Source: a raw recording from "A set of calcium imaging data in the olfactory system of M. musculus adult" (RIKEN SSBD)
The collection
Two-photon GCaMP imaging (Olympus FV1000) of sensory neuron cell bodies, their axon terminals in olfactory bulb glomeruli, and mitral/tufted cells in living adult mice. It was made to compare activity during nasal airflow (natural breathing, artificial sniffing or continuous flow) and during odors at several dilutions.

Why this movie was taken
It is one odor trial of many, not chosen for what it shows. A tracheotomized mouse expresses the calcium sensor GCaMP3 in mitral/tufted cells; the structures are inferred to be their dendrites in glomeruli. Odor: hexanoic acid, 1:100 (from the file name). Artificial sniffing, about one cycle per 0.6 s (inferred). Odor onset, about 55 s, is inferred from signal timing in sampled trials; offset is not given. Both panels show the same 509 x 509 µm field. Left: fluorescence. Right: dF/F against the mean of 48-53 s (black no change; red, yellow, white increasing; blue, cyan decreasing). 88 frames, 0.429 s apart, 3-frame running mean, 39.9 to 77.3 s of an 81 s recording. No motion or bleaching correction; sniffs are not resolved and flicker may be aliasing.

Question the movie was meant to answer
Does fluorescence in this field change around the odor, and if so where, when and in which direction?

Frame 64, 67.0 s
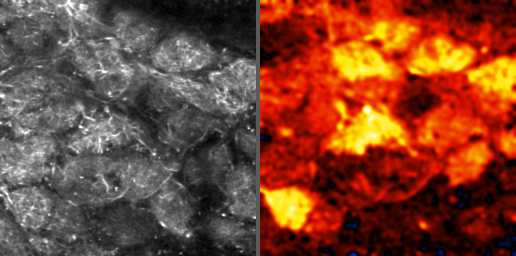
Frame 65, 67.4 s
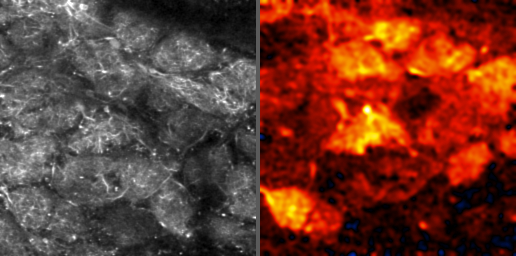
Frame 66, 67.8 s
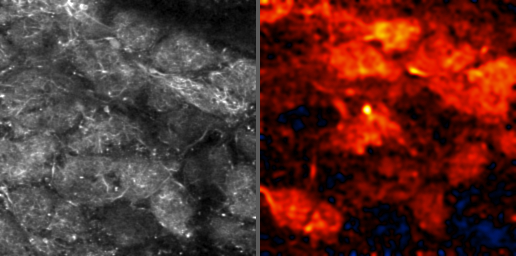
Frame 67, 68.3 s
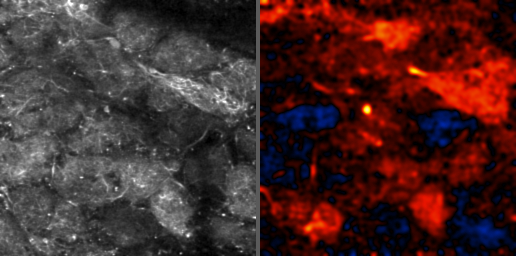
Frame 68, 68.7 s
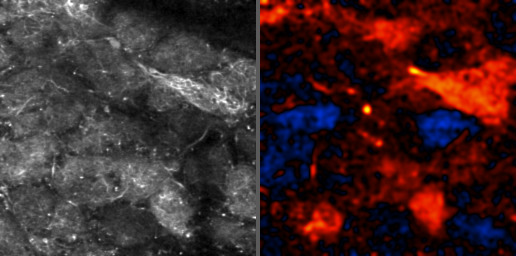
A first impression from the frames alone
Activity moves from the outer part of an apparent glomerulus into its adjoining dendritic bundle after the odor. Frames show: the outer part is a strong odor responder, while the bundle is only modestly raised. When the odor signal collapses at 67.4-68.3 s, the outer part falls and the bundle climbs for about 2 s to its maximum near 70.9 s, then stays clearly raised to 77.3 s. Slow GCaMP3 decay cannot produce a rise. Inference: these may be two glomeruli, with the bundle released from inhibition held during odor, driven by lingering odorant at falling concentration, or self-sustained by recurrent excitation. Off-responses in mitral cells are known, but a plateau of 9 s or more confined to one dendritic bundle is less expected. The summary says it recurs in two other trials of this field.

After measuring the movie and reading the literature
Some smell-processing clusters brighten after the odor ends
In one living mouse's smell center, a cluster of nerve-cell branches responds when an odor starts, falls partway back while it lasts, then brightens again as the odor signal ends and stays bright for about nine seconds; this was clear in two of three repeats and weak in the third.

The cause of this response cannot be tested here: there is no recording of the sensory input, no dose series and no airflow trace. What can be tested is the response itself.

The late brightening is real: clear in 2 of 3 trials, weak in the third. In the main movie the elongated bundle peaks at 67% when odor starts, falls partway to 31% while it lasts, then, as strong responders collapse, rises to 78% and is still at 59% at the end of the clip. Trial 9 goes 49, 14, 73%; trial 7 only 85, 47, 60%, a step of 13 points against pre-odor variation of 7. Drift, saturation, baseline choice and the 3-frame averaging do not explain it, though averaging blurs timing.

The first reader's description needs correcting. Activity does not move from the outer part into the bundle: the bundle has its own onset peak in every trial, and the outer part rebounds too in 2 of 3. They separate into different spatial factors, which suggests two adjoining glomeruli (inference). Nor is the bundle alone: three or four regions rise after odor in each trial, although they remain a minority, 12 to 36 of about 375 tiles.

Release from inhibition is possible, about even odds. One glomerulus, at lower right, fell below baseline during odor in one trial and then rose, and strong responders undershoot. But the bundle never fell below baseline. My first reading, that a deeper dip gives a larger rebound, failed: the fall is 35 to 38 points in every trial, and across tiles larger falls go with smaller late signals. Recovery of sensory input as strong odorant clears is almost as likely, and glutamate imaging elsewhere found suppression of these dendrites usually mirrored in their input. Self-sustained activity is less attractive because the plateau decays; a sniff-like ripple hints at airflow drive but is present before odor and matches between only one of three trial pairs.

The source paper was not found. The nearest paper opened, PMC13066794, images the same compartment in mouse glomeruli and reports OFF responses opposite to ON responses, including rebound after suppression. Off-responses in mitral cells and rebound in juxtaglomerular cells are also in print.

What is left is a reproducible local example from one field of one mouse, with a large and roughly nine-second plateau under artificial sniffing. It is a new case of a known kind.

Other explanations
1. Input effect, about 40%: sensory neurons or terminals adapted, blocked or suppressed by strong odor recover as odorant washes out. For: activity as odor arrives and again as it leaves; slowly declining plateau; constant partial fall. Against: strong responders are near or below baseline within about 2 s while the plateau lasts about 9 s. Untested; needs lower dilutions and terminal imaging. May act together with the leading explanation.
2. Self-sustained recurrent excitation, about 5% alone. Against: late signal keeps a 0.7 Hz ripple, the alias expected for a 0.6 s sniff, matching between trials 8 and 9 (0.89 bundle, 0.94 lower right). This is weak: trials 7 vs 8 and 7 vs 9 do not match in phase (-0.32 to 0.04), the ripple exists before odor (0.79), and its relative size grows only from 2.0-2.3% to 2.6-3.1%, so movement is not excluded.
3. Focus drift or movement: less than 3%; a small axial shift is not fully excluded without a second channel.
4. Slow GCaMP decay: excluded, because the signal rises.
5. Loss of neighbors' glow: cannot raise the bundle's total. Light spreading from the outer part into the bundle is also unlikely, since in trial 7 the bundle rises while the outer part falls.
6. Processing of the data: a 3-frame mean cannot make a rise lasting 20 frames but blurs timing; un-subtracted detector offset changes sizes, not sign; baseline choice tested. The clip ends at 77.3 of 81 s, so the end of the plateau is not seen.
7. Blood flow: unlikely as cause of the rise (inference); may contribute to undershoots.
8. Airflow change at offset: untestable without a flow trace. PMC3610170 warns of this in awake mice; sniffing here is artificial (inferred).

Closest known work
PMC13066794 (opened): closest. Two-photon GCaMP6f imaging of mitral/tufted dendrites in mouse glomeruli; ON and OFF responses distinct and anticorrelated; names rebound excitation of glomeruli suppressed during odor and proposes release from inhibition. Same: preparation, compartment, OFF-activated glomeruli. Differs: 5 s odors without hexanoic acid, population vectors, no artificial sniffing that I saw; here the field-wide anticorrelation is weak (-0.31, -0.21, -0.13). Left as new: only the size and roughly 9 s duration in individual glomeruli under artificial sniffing.
PMC4219419 (opened): mitral cells occasionally show off-responses; none in almost 1000 external tufted cell-odor pairs. Differs: cell bodies.
PMC3578271 (opened): OFF and rebound-after-inhibition in juxtaglomerular cells; 2% of 91 responding glomerular regions OFF, 11% inhibited. Differs: cell type, transient OFF.
PMC8059884 (opened): diverse glutamate and mitral/tufted calcium dynamics under artificial inhalation, including adaptation and suppression; no OFF plateau in the passages read.
PMC6397952 (opened): mitral/tufted cells selective for concentration decreases. Differs: spikes over single sniffs.
PMC3610170 and PMC5719977 opened; no matching plateau in the passages read. Patterson et al. 2013 (odor afterimage) not found, not opened.

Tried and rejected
Transfer from outer part to bundle: rejected, the outer part rebounds in 2 of 3 trials and the bundle has its own ON peak in 3 of 3. Confined to one bundle: rejected, 3-4 regions rise per trial. Deeper dip gives larger rebound: rejected, fall constant across trials and tile correlation of the opposite sign. Ripple as proof of sniff pacing: not supported, present before odor and matching in only 1 of 3 trial pairs. Field-wide inverted afterimage: weak. Movement, saturation, duplicated movies, baseline choice: do not explain it.

